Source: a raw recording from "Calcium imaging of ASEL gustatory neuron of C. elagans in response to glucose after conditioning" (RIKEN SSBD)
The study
Adult worms expressing the FRET calcium indicator YC2.60 in ASEL were fed overnight on NaCl-free plates with 100 mM glucose (conditioned) or without it (naive), then held in a microfluidic device while glucose at the nose was stepped down and back up. The groups are naive wild type (control), conditioned wild type and conditioned unc-13(e51), a mutant defective in synaptic transmission.

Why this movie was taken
It is one of several recordings of conditioned wild-type worms, made for comparison with the other groups. It was not chosen for what it shows and may be uneventful. Panels show the same field of the head: CFP (left), YFP (middle), YFP/CFP ratio (right; blue 1.6 or less, lower calcium, to red 4.5 or more, higher calcium; brightness follows total fluorescence). There are 241 frames, about 0.55 s apart, over about 131 s; 0.4 µm per pixel. Glucose goes from 15 to 0 mM at about frame 101 (55 s) and back to 15 mM at about frame 201 (110 s); these switch frames are inferred from the protocol. Images are background-subtracted and smoothed, without motion, bleaching or bleed-through correction; movement and focus affect brightness, and colour at dim edges or in autofluorescent tissue is not a calcium readout.

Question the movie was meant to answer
Does the ASEL calcium signal change when glucose is removed or returned after glucose conditioning, and if so when and in which direction?

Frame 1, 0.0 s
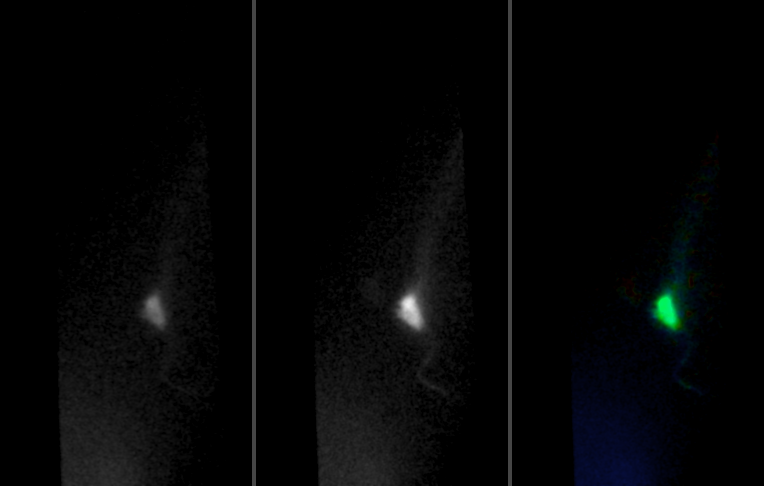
The neuron on view is ASEL, the left member of the ASE gustatory pair. It sends a dendrite to a ciliated ending at the nose, where it samples dissolved chemicals, and an axon into the nerve ring to signal to interneurons. From work on salt taste, ASEL is an ON cell: a rise in NaCl acts through receptor guanylyl cyclases and cGMP-gated TAX-2/TAX-4 channels, depolarising the cell and letting calcium in. Whether glucose uses the same route cannot be told from this recording. Calcium binding to YC2.60 increases energy transfer from CFP to YFP, so the YFP/CFP ratio rises.

This worm spent the night on glucose without salt, and the experiment asks how its ASEL responds when glucose is removed and then returned. The unc-13 group tests whether any effect of conditioning depends on synaptic transmission.

For now the nose should be in 15 mM glucose. The soma has a fairly even, mid-scale ratio, a starting level that cannot yet be called rest or sustained activity. A faint process runs toward the nose, consistent with the dendrite, and a thin curved one behind the soma is probably the axon; both are too dim for a reliable calcium reading. The low-ratio haze further back is probably autofluorescent tissue.

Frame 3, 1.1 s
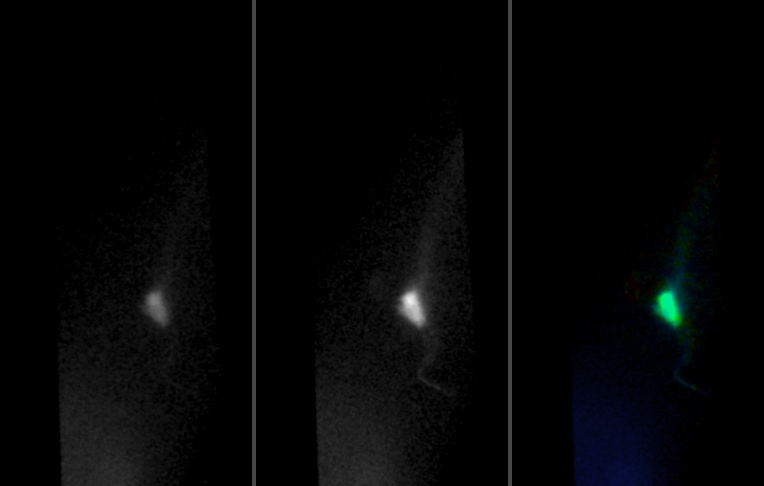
ASEL holds close to its starting calcium level while glucose should still be constant at the nose, so no clear response is visible, and none is expected from a steady stimulus. The soma's YFP/CFP ratio stays mid-scale and edges down very slightly over the second. That could be a small fall in calcium, for example from spontaneous fluctuation, but it could equally be early YFP bleaching under the excitation light or a slight focus change, and three frames cannot separate these. Continued slow decline through the steady-glucose period would favour bleaching or a settling baseline, whereas a rebound would favour fluctuation.

The soma shifts slightly toward the nose, and the presumed axon moves and changes its bend a little, so the head is probably making small movements in the channel. These are not signs of neuronal activity.

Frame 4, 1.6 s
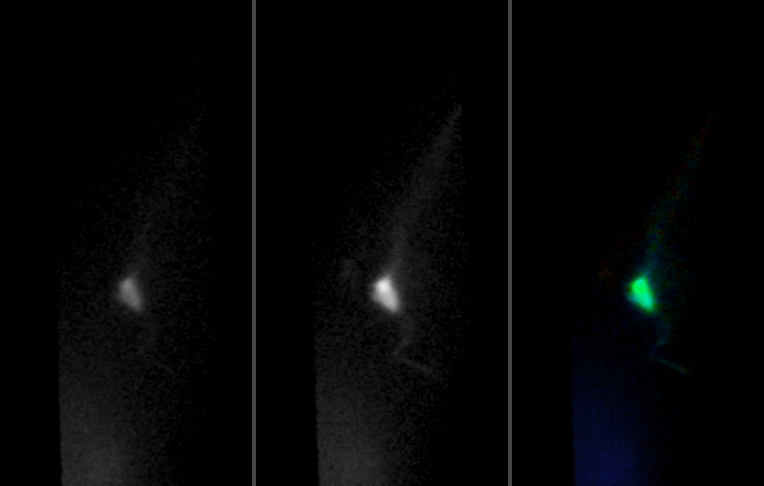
ASEL stays near its baseline calcium level while the worm moves its head. The soma is carried sideways and toward the nose by nearly its own length in about half a second, with the process leading to the nose and the presumed axon moving along with it. Body-wall and head muscles contracting against the channel probably cause this. The movement is larger than before, but the soma's YFP/CFP ratio remains mid-scale, with no rise or fall that would suggest ASEL responded to it.

The ratio now looks slightly higher at the soma's nose-facing end than at its rear. A real calcium gradient across so small a cell body is possible, but the difference appears during fast movement, so a focus change or small mismatch between the CFP and YFP images is more likely. The presumed dendrite can be followed further toward the nose, probably because the head has tilted into focus; it is still too dim to read calcium from.

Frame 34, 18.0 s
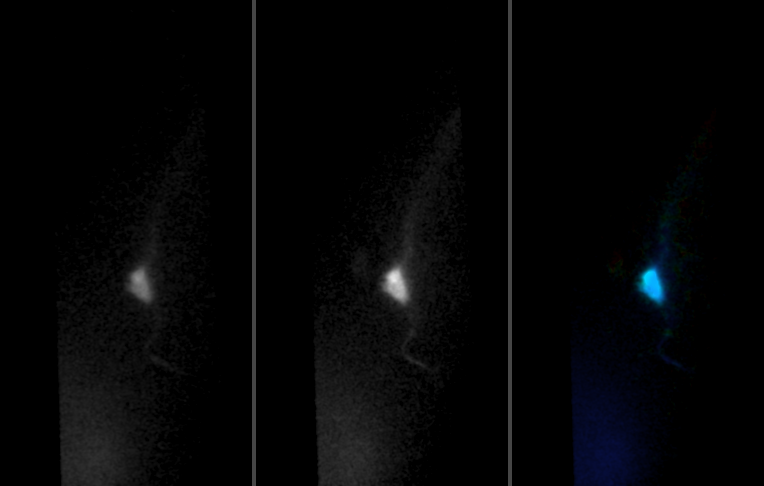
ASEL's calcium is probably falling, although glucose should still be steady at 15 mM. The soma's YFP/CFP ratio drops from about 2.8 to about 2.1-2.2. It dips to 2.5 by 6.0 s, rebounds to 2.7 at 6.5 s, then slides steadily until about 13 s and slows, reaching its lowest level near 16 s. The soma dims slightly in YFP and brightens in CFP, as expected when calcium leaves YC2.60 and FRET decreases. Acceptor bleaching would do the same, but the rebound and later slowing fit it less well than a calcium decline.

The starting level was therefore probably raised. Reduced calcium entry, with pumps and exchangers clearing the rest, could produce a fall over seconds. The trigger is unknown: spontaneous activity or recovery from loading or light onset are possible, but the switch to zero glucose is not.

The soma's two ends stay within a few percent of each other throughout the fall, so the small difference between them gives no evidence of a lasting calcium gradient.

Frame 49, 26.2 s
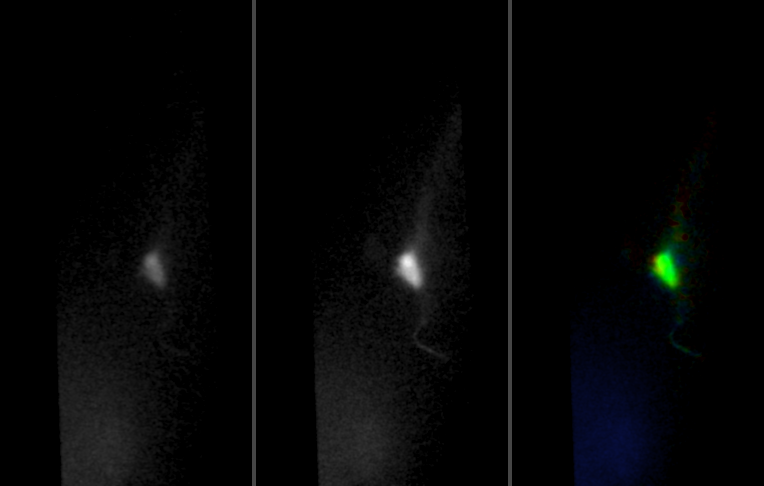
ASEL's calcium rises again with glucose presumably still at 15 mM, so this neuron fluctuates without the programmed stimulus. The soma's YFP/CFP ratio climbs from about 2.2 to 3.1, slightly above its starting level, in two stages: a step up to 2.5 by 19.6 s, a plateau with a slight dip near 22.9 s, then a faster rise to 26.2 s. CFP dims clearly while YFP stays bright, as expected when YC2.60 binds calcium, and the tissue behind keeps its low ratio, arguing against a change in illumination.

Bleaching cannot reverse, so this rebound makes it an unlikely main cause of the earlier fall; simple settling after light onset also fits less well. Renewed calcium entry, probably through voltage-gated channels after depolarisation, could drive the rise; intrinsic activity, input from other neurons or mechanical stimulation are possible triggers. In other recordings ASEL's depolarisation is regenerative and depends on the L-type channel EGL-19 (PMC6401061).

The head shifts toward the nose late in the rise, so the highest ratio at one soma edge may be mismatch. Any glucose response must now stand out from these swings.

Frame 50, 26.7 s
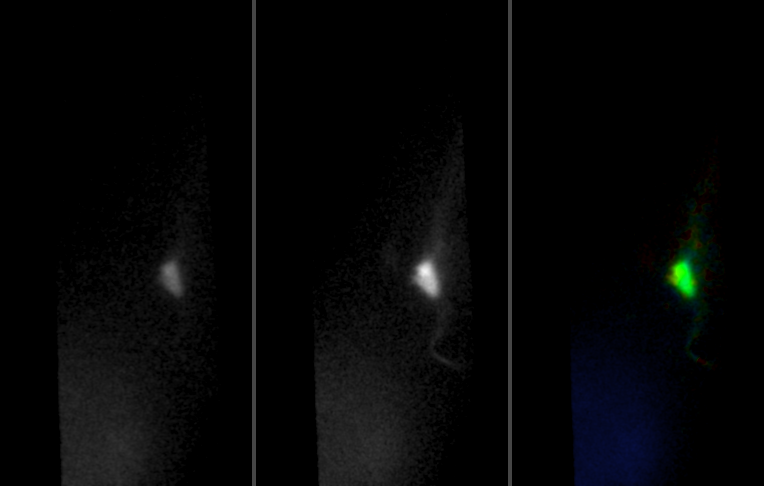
ASEL's calcium holds at the level it has just climbed back to, so the rise shows no clear continuation over this half-second. The soma's YFP/CFP ratio stays near 3 and both channels keep about the same brightness. A pause would be expected if calcium entry and clearance were briefly balanced, but one frame step cannot tell a peak from a short plateau like the one earlier in this rise.

The head moves again, carrying the soma sideways by about half its length and slightly away from the nose, with the presumed axon following. ASEL shows no matching calcium jump, though a slower response to movement would not yet be visible.

The higher ratio stays on the same side of the soma although the head has changed direction. This makes motion lag a weaker explanation than I suggested; a fixed offset between channels or an unreliable dim edge now seems more likely than a local calcium signal.

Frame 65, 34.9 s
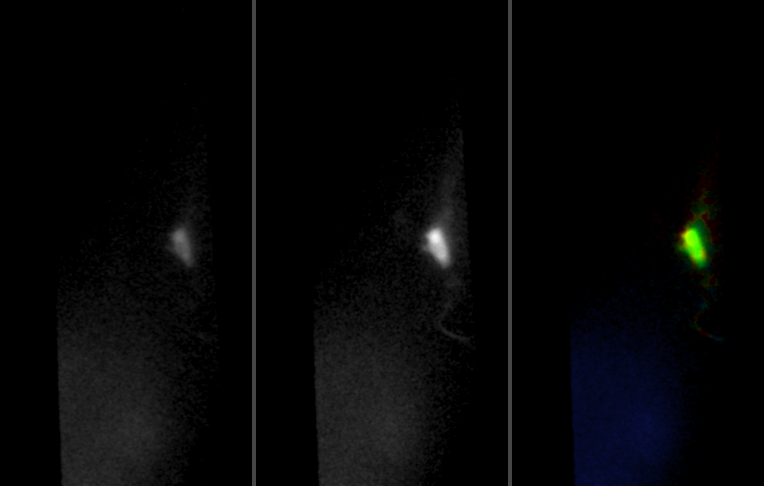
ASEL's calcium continues up to a brief peak, dips modestly, then climbs to a second similar peak, so the neuron keeps fluctuating about 20 s before glucose should be removed. The soma's YFP/CFP ratio reaches about 3.35 at 27.3-27.8 s, eases to 2.9 by 30.6 s and stays near 3 until 33.3 s, then rises to about 3.4 by 34.9 s. The level at 26.7 s was therefore a pause on the way up. Calcium entry probably fell slightly below clearance after the first peak before a new depolarisation, from intrinsic activity or network input, tipped the balance back.

The first peak stands while the soma is almost still, just after its sideways jump. The second comes as the head carries the soma toward the nose by about its own length, so mechanical stimulation or shared motor-related input could contribute, and a change in focus or local background could inflate the ratio. Two peaks of the same size, one with the soma nearly still, make calcium the better explanation. The tissue behind keeps its low ratio, which argues against a field-wide shift.

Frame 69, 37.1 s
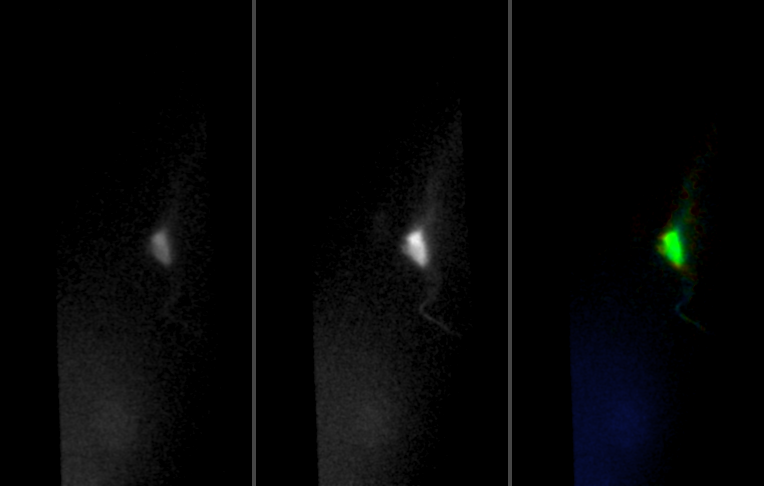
ASEL's calcium probably passes a small peak and falls back, still about 18 s before glucose should be removed, so this rise was another brief fluctuation rather than a lasting shift. The soma's YFP/CFP ratio stays near 3.4 at 35.5 s, starts down by 36.0 s and is close to 3.1 by 37.1 s, still above its starting level of about 2.8. If depolarisation ended, reduced calcium entry with continued pumping and exchange could produce this decline.

The ratio stayed high for about half a second while the head was almost still, which modestly favours calcium over a purely movement-driven rise, but that is too short to settle it. The fall then accompanies a sideways drift of about two-thirds of a soma length, and the presumed axon becomes clearer, so a change in focus or local background could contribute. The axon's apparent ratio also drops, but it is too dim to show calcium leaving the process.

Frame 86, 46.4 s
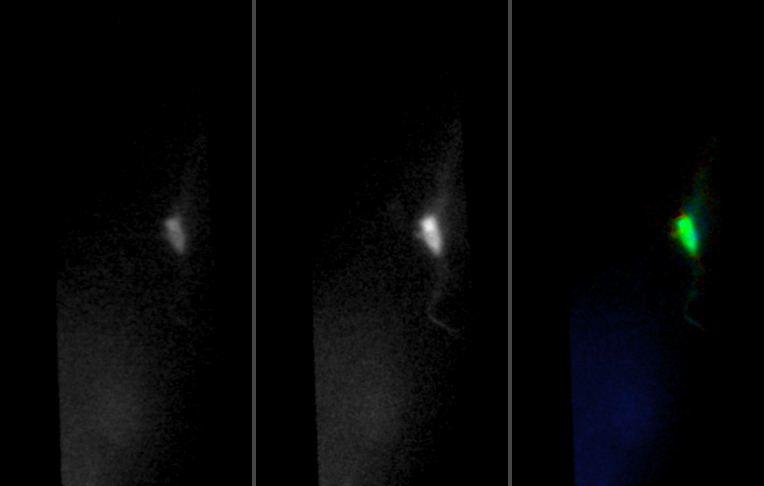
ASEL's calcium goes through another full swing, falling and recovering with glucose still presumably at 15 mM. The soma's YFP/CFP ratio declines from about 3.1 at 37.1 s to 2.4 at 43.1 s, falling fastest before 40.4 s, then returns to about 2.9 by 45.8-46.4 s. The rise takes about half as long as the fall. Reduced entry with continued clearance could give the slower decline, and renewed depolarisation opening calcium channels the quicker recovery, although this movie does not record voltage.

The head only drifts slowly, by about two-thirds of a soma length in all, and the ratio is already climbing by 44.8 s with the soma almost still. So large head movements are not needed for these swings, which weakens both motion artefact and movement-linked input as general explanations; intrinsic activity or synaptic input remain possible.

ASEL thus approaches glucose removal, about 9 s away, after a rise, so an upward change at the switch could be mistaken for its continuation.

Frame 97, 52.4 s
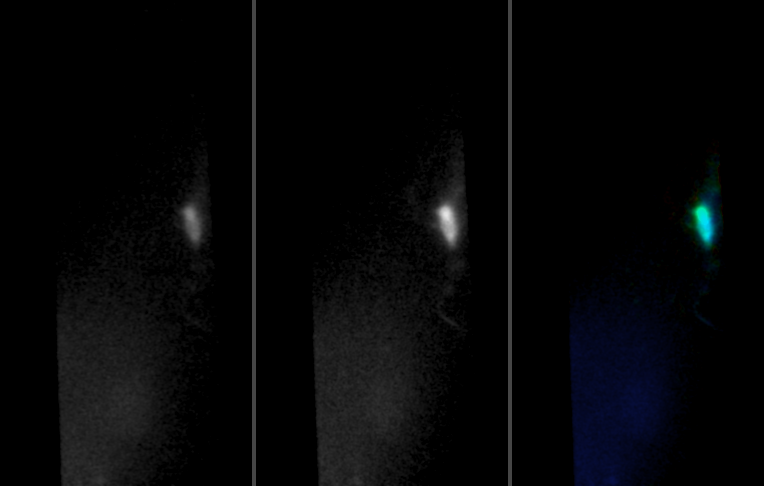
ASEL's calcium falls again before glucose should be removed, so the recovery to 46.4 s was one more brief upswing. The soma's YFP/CFP ratio is about 2.8 at 47.5 s, already edging down, then slides to roughly 2.4-2.5 by 52.4 s, with at most a short pause around 49 s. This resembles the earlier slow declines: depolarisation probably wanes, calcium entry drops, and pumps and exchangers clear the remainder over seconds.

The head drifts steadily by about two-thirds of a soma length, bringing ASEL close to the edge of the imaged field, so local background or focus may contribute. However, the drop spreads through most of the soma and the tissue behind keeps its low ratio, which favours calcium.

ASEL now nears the switch, about 3 s away, while falling rather than rising. A further fall could simply continue this decline, and a rise could be another spontaneous rebound like those after earlier troughs, so only an unusually large, fast or sustained change would suggest a glucose response.

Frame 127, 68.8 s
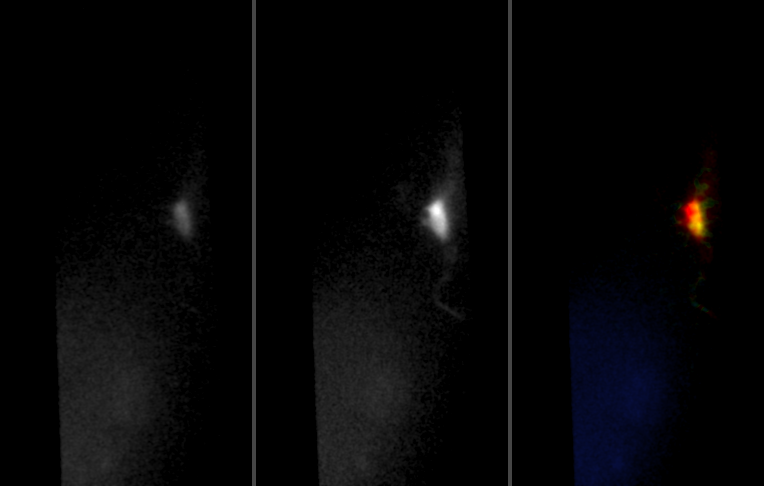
ASEL responds to the removal of glucose with a large, sustained calcium rise, the kind of change my last note said would be needed to stand out from its fluctuations. The soma's YFP/CFP ratio is flat at about 2.4 up to the inferred switch, jumps to 3.2 in the next frame (55.1 s), passes 4 by 56.8 s and reaches about 4.4 by 59 s, then stays above 4 with slight easing to 4.2 by 68.8 s. Earlier peaks reached only about 3.4 and faded within seconds. YFP brightens while CFP dims, and the tissue behind keeps its low ratio, so focus or movement is an unlikely cause.

The first step is more than twice as large as any single-frame rise before it, and it starts from a flat trough at the inferred switch, so a spontaneous rebound is an unlikely source. In two naive and two other conditioned wild-type recordings of this set, ASEL also rises first in this same frame, so the response is tied to the switch and does not require glucose conditioning.

Removing glucose probably depolarises ASEL, directly or through synaptic input, and continued calcium entry balances clearance at a higher level. YC2.60 binds calcium very tightly (Kd about 40 nM, PMC4243560), which could flatten the plateau. ASEL is an ON cell for salt, so a rise on removal suggests glucose is handled differently.

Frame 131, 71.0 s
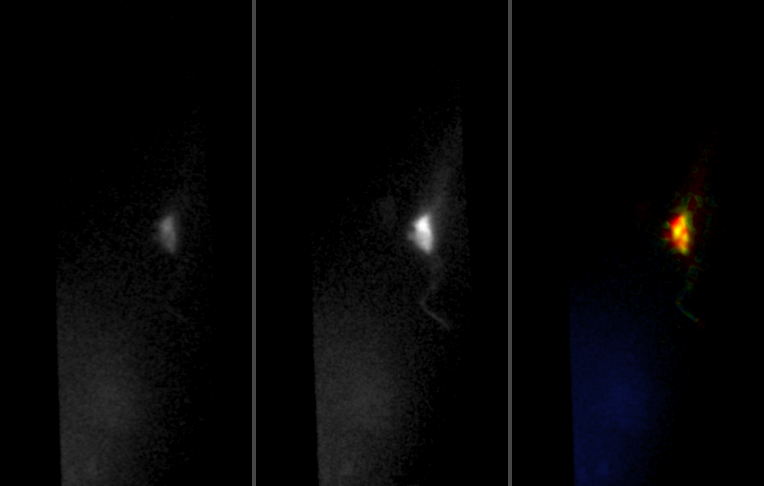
ASEL keeps its calcium high about 15 s after glucose was probably removed, so the response is still a sustained elevation. The soma's YFP/CFP ratio stays around 4, a little higher at 69.9 s and slightly lower by 71.0 s. Those differences are about as large as the variation between neighbouring frames, so they do not yet show that the slight easing I noted at 68.8 s is becoming a decline. Calcium entry is probably still nearly matching pumping and exchange, through continued depolarisation of ASEL itself or ongoing synaptic input. Because YC2.60 binds calcium tightly, a modest fall from a high level might also barely lower the ratio.

The head carries the soma sideways and away from the nose by about half its length, moving it away from the edge of the imaged field. The ratio survives this shift, which makes a local background effect at that edge an unlikely source of the plateau.

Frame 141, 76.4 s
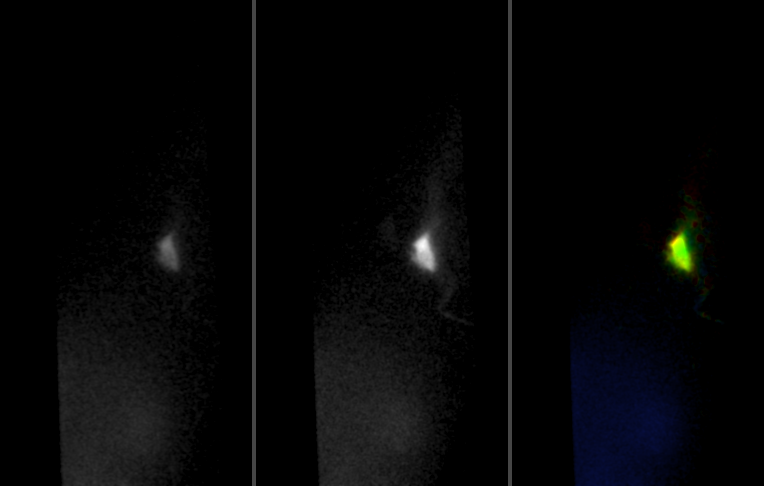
ASEL's calcium probably begins to fall more clearly about 21 s after glucose was likely removed, although glucose should not return until about 110 s. The soma's YFP/CFP ratio stays near 4.1 through 75.3 s, after sliding slowly from about 4.4 near 64 s, then drops to about 3.5 by 76.4 s. This fall of more than half a unit in about a second is faster than the earlier multi-second falls. A closing calcium entry route with continued pumping and exchange could cause it, through adaptation, loss of synaptic drive or the end of a long depolarised state. High-affinity YC2.60 may also have made an earlier calcium decline look shallow until the sensor left its flat range.

The drop accompanies a small shift of the head away from the nose and a sharper soma outline, so focus may exaggerate its speed. Still, most of the soma changes and the tissue behind does not, favouring calcium. A continued fall would show the response is transient; a rebound would make this a dip.

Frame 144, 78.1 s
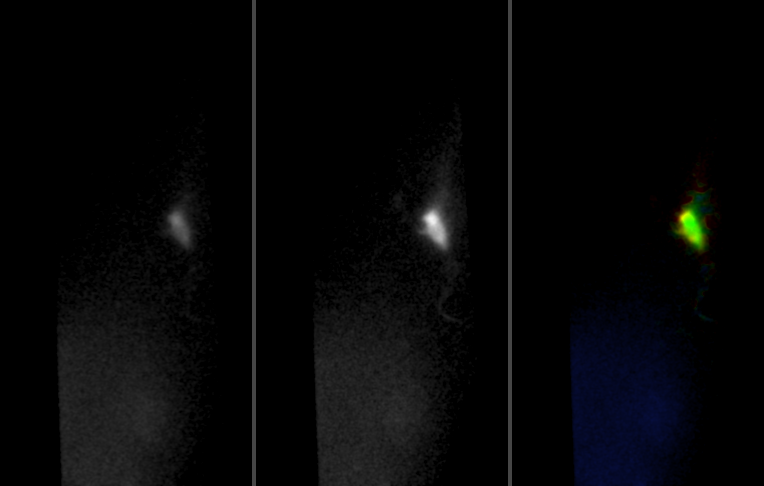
ASEL's calcium stays down after its sudden drop and probably falls a little further, but much more slowly, with glucose presumably still absent. The soma's YFP/CFP ratio holds at about 3.5 to 77.0 s, eases to 3.3 at 77.5 s and is about 3.4 at 78.1 s. The lack of clear rebound makes a momentary dip less likely and favours a partial end to the sustained response, although under two seconds is too short to rule out recovery. The neuron is still well above its 2.4 trough before the switch, close to the highest level it reached then. Some calcium entry may persist after adaptation or reduced synaptic drive, so pumps and exchangers no longer lower calcium as quickly. Slow calcium release from YC2.60 could also delay the ratio.

The head then carries the soma toward the nose by about half its length, mostly in the last half-second. The lower ratio survives this reversal, which weakens focus change as the main cause of the drop.

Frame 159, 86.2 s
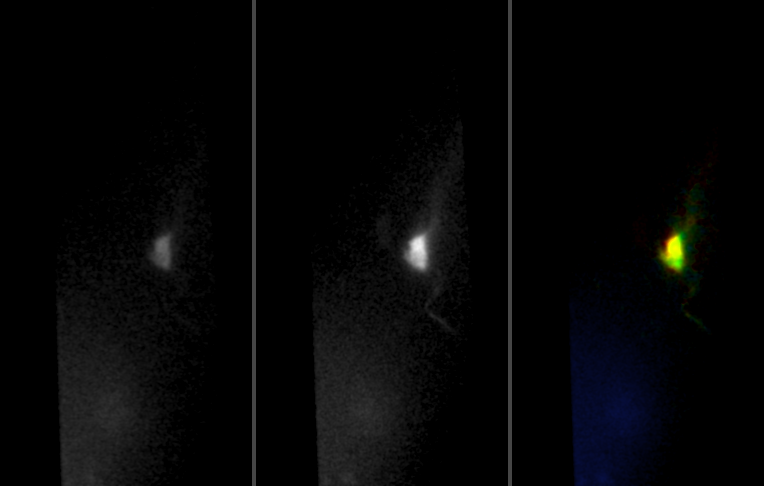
ASEL's calcium partly recovers while glucose is presumably still absent, so the drop near 76 s did not lead to a steady return to baseline. The soma's YFP/CFP ratio climbs from about 3.4 to 3.7 by 79.7 s, stays near 3.65 through 83.5 s, rises to nearly 4 at 84.6-85.2 s and is back to about 3.7 and falling by 86.2 s. YFP stays strong relative to a dimmer CFP, and the tissue behind keeps its low ratio. Calcium entry probably persists at a reduced level after the plateau, with the neuron's own activity or fluctuating synaptic input adding brief increases.

The 85.2 s peak is less certain, because it begins with the soma close to the edge of the imaged field. The head then carries ASEL away from that edge by about a soma length, and the ratio falls but stays above its 78.1 s level. The earlier level of about 3.65 lasted while the soma moved both away from and toward the edge, which favours a real recovery, so my reading of a partial end to the response now needs qualifying: calcium is lower than on the plateau but unsteady.

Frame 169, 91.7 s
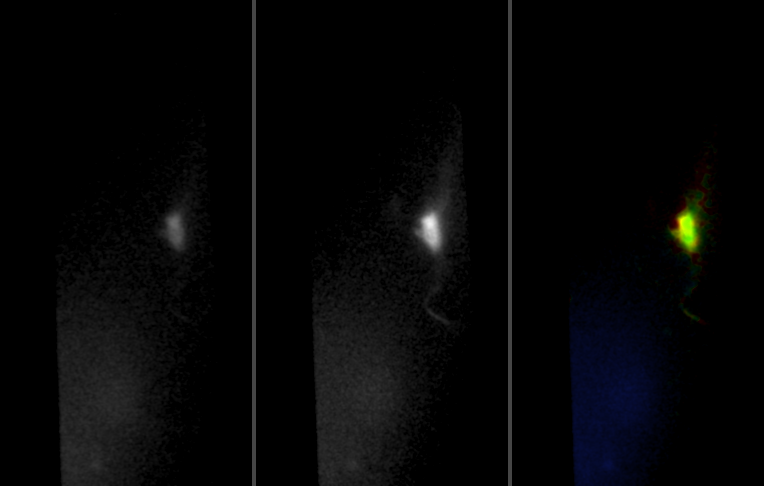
ASEL's calcium dips and partly recovers with glucose presumably still absent, so the neuron now seems to be fluctuating rather than holding its response to glucose removal. The soma's YFP/CFP ratio falls from about 3.7 to 2.8 by 89.0 s, rebounds to about 3.3 by 90.1 s, and reaches roughly 3.6 by 91.7 s after a brief pause. CFP brightens at the trough and dims again on the rebound, as expected for YC2.60 losing and regaining calcium. The quickest part of the rebound comes with the soma almost still, which argues against a movement artefact; the last increase accompanies only a slight drift.

The recovery I noted at 86.2 s was therefore brief. The trough lies within the range before the switch, but the rebound already slightly exceeds the highest level reached then. The elevation thus seems to have become intermittent, perhaps through adaptation or reduced synaptic drive, with bouts of calcium entry alternating with clearance.

